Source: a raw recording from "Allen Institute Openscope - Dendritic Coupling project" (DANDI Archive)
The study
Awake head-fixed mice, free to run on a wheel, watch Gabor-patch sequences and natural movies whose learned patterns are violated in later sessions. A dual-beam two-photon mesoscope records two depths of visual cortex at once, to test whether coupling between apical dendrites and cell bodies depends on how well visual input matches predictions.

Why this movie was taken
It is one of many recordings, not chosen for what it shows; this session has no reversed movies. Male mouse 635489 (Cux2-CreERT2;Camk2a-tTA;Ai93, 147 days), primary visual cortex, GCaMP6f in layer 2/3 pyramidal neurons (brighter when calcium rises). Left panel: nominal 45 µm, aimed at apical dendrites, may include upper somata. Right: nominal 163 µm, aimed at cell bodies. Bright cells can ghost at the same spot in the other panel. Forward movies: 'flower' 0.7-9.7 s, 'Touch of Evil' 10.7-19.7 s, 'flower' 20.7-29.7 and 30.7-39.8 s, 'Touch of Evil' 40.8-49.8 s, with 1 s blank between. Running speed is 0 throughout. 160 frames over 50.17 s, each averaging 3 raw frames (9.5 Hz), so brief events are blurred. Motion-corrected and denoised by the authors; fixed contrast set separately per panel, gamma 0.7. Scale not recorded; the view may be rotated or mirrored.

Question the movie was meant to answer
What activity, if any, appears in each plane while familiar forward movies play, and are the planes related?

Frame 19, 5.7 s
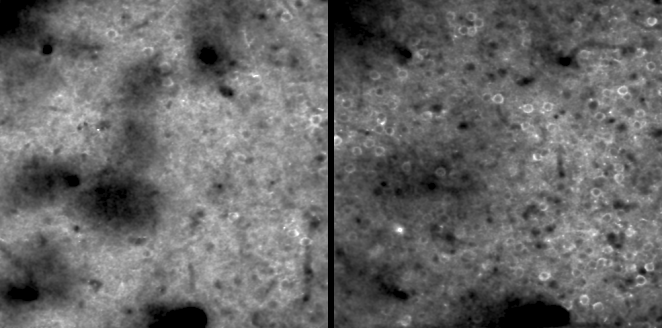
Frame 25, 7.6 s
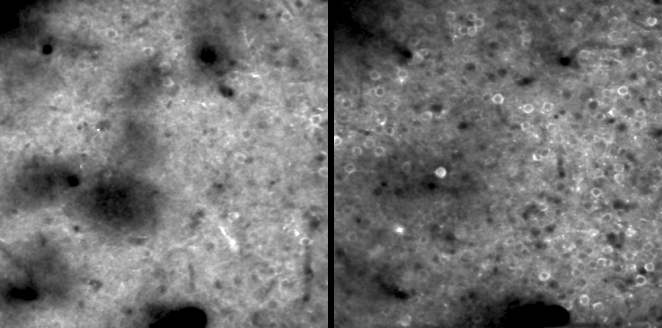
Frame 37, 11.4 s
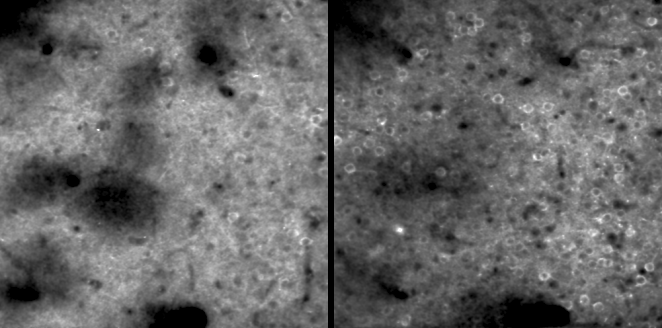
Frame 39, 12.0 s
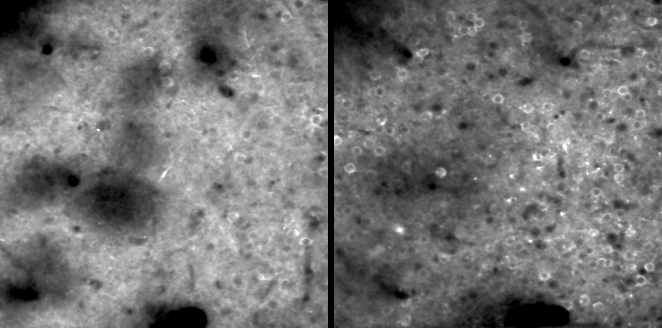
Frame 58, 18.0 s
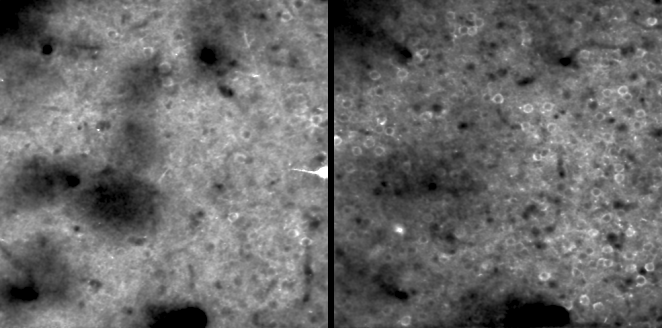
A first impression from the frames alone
The first and third flower clips recruit the same small ensemble, and the second clip largely skips it. Seen: the upper soma and a deep soma are both bright early in the first flower clip (0.6 to 4.4 s and 2.2 to 3.2 s) and again early in the third (30.6 to 34.4 s and about 31.2 to 33 s). The tapered segment and a different deep soma then fire nearly 7 s into both clips. In the second clip both somata of the early pair stay at baseline, the late soma is silent, and only the segment fires, about 1.4 s earlier in the clip. Inference: the failures across cells may belong to the whole presentation (cortical state, or the preceding clip being Touch of Evil) and not be independent cell-by-cell unreliability. What preceded the first clip is not given, and three presentations cannot separate context from chance.

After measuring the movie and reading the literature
Repeats of one film clip recruit different cells
While a still mouse watched the same 9-second flower film three times, four selected spots in visual cortex lit up in the first and third showings but only one did in the second, when other cells were active, so this looks like ordinary unreliable responding and not a failed showing.

The test this claim needs, covariance of success and failure across all flower showings with pupil and preceding clip, could not be run: the excerpt is 480 of 37,411 raw frames and holds three showings. The broader claim of a repeating ensemble also weakens once the selected cells are removed.

What is seen is simple. Four of four named elements respond in the first and third showings and one of four in the second, where the tapered segment fires 1.3-1.75 s early. Drift, repeated frames and saturation do not explain it. The deep somata ghost in the superficial panel, but the segment and upper soma are not their ghosts. Two corrections matter: the early pair is already active at or before the nominal start of both clips, and the late soma also fires in a Touch of Evil showing.

Averaging three raw frames blurs timing to 0.31 s, and the authors' denoising may spread events in time, so the pre-onset rise is uncertain. Neither would erase three elements from one showing. The choice of excerpt, and of elements within it, could however create the impression of an ensemble.

Was the second showing a failure as a whole? It was not quiet. Of 116 regions, 26, 22 and 20 respond in the three showings; excluding the four elements, summed activity is 782, 754 and 421. Of 57 flower responders, 48 fire in only one showing, 7 in two and 2 in three. Seven of 39 match in time between showings one and three (null 1.4, p 0.0005), but only 3 of 35 without the selected four (p 0.057). The other two pairings are at chance. The same shuffle calls unlike films similar in a running mouse (p 0.0005-0.0015), so it cannot isolate film content. The lopsided pairs have a post hoc p of 0.14.

I infer ordinary sparse, unreliable responses, partly timed to the film. A change in state or gaze, or chance coincidence of spontaneous events, are live rivals; cause is untested. A low overall gain is poorly supported. No other movie could test the pattern: the only other one with three flower showings had too few responders, and two with two showings gave repeats at chance.

The nearest paper I opened, PMC8397750, already describes sparse timed episodes with variable strength in mouse V1, and PMC9481246 ties repeat similarity to pupil change. What is left as new is one instance, with a superficial segment shifting while a distant deep soma is silent. No paper from this dandiset was found.

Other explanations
1. Presentation-level change in which cells respond (arousal, gaze), about 15%. For: lopsided pairs. Against: segment and R(267,115) still respond in F2; p 0.14. Untested: pupil and eye data absent, three showings only.
2. Chance coincidence of spontaneous events, about 13%, strongest for the early pair. For: activity before or at nominal onset; p 0.057 without the four; the late soma also fires outside flower; shuffle false positives in rec_15984928. Against: late soma and segment each recur within 0.5 s at about 7 s in F1 and F3.
3. Preceding clip Touch of Evil, about 4%. For: F2 follows it, F3 follows flower. Against: predecessor of F1 unknown; one instance of each; no replicate.
4. Whole-population low gain in F2, about 2%. For: summed activity lowest with all ROIs (713 against 1101 and 837). Against: the order reverses against F3 without the four (754 against 421); neuropil does not dip (1875, 1886, 1902).
5. Motion, focus, ghosting or denoising, about 1% for the F1/F3 versus F2 pattern.

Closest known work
Nearest: PMC8397750 (opened, passages): awake mouse V1 L2/3, 30 repeats of a movie; sparse episodes precise in time but variable in gain, high trial-to-trial variability, some low-amplitude population responses. Same: sparse episodes that vary in strength. Differs: many trials over weeks, one plane. Left as new: only this instance, with a superficial segment firing early while a distant deep soma is silent.
PMC9481246 (opened, passages): similarity of V1 population responses between movie repeats depends on pupil change. Same: the proposed presentation-level cause. Differs: spikes, pupil measured, many repeats.
PMC4534383 (opened, passages): V1 variability as shared gain plus offset. Differs: a global gain does not fit F2 here.
PMC10619982 (opened, passages): V1 movie tuning persists during immobility; 60 trials.
PMC8376248 and PMC10860604: abstracts only; stable and transient L2/3 ensembles, and pattern violations in somata and dendrites.

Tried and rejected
Against my own reading: removing the four elements drops the F1-F3 population correlation from 0.219 to 0.018 and the time-matched count to 3 of 35, p 0.057. The independent-shift test of a check also gives p 0.005 for unlike films (worms-flower in rec_15984122; three pairs in rec_15984928), so its p values are not evidence of film-specific timing. A whole-population shift null reaches 0.182 at its 95th percentile, close to 0.219.
Touch of Evil control in this movie: 7 of 78 time-matched, null 3.7, p 0.06, so film timing is only suggestive there too.
Unlike pairs in this movie: none below p 0.05 with all ROIs; Touch of Evil 1-flower 2 reaches p 0.0505 without the four and 0.044 in a check.
Global neuropil dip in F2: not found.
Could not be run: covariance over all flower showings, regression on pupil, gaze or preceding clip.
'Timing p' values printed with zero co-responders in a check are meaningless and were ignored.

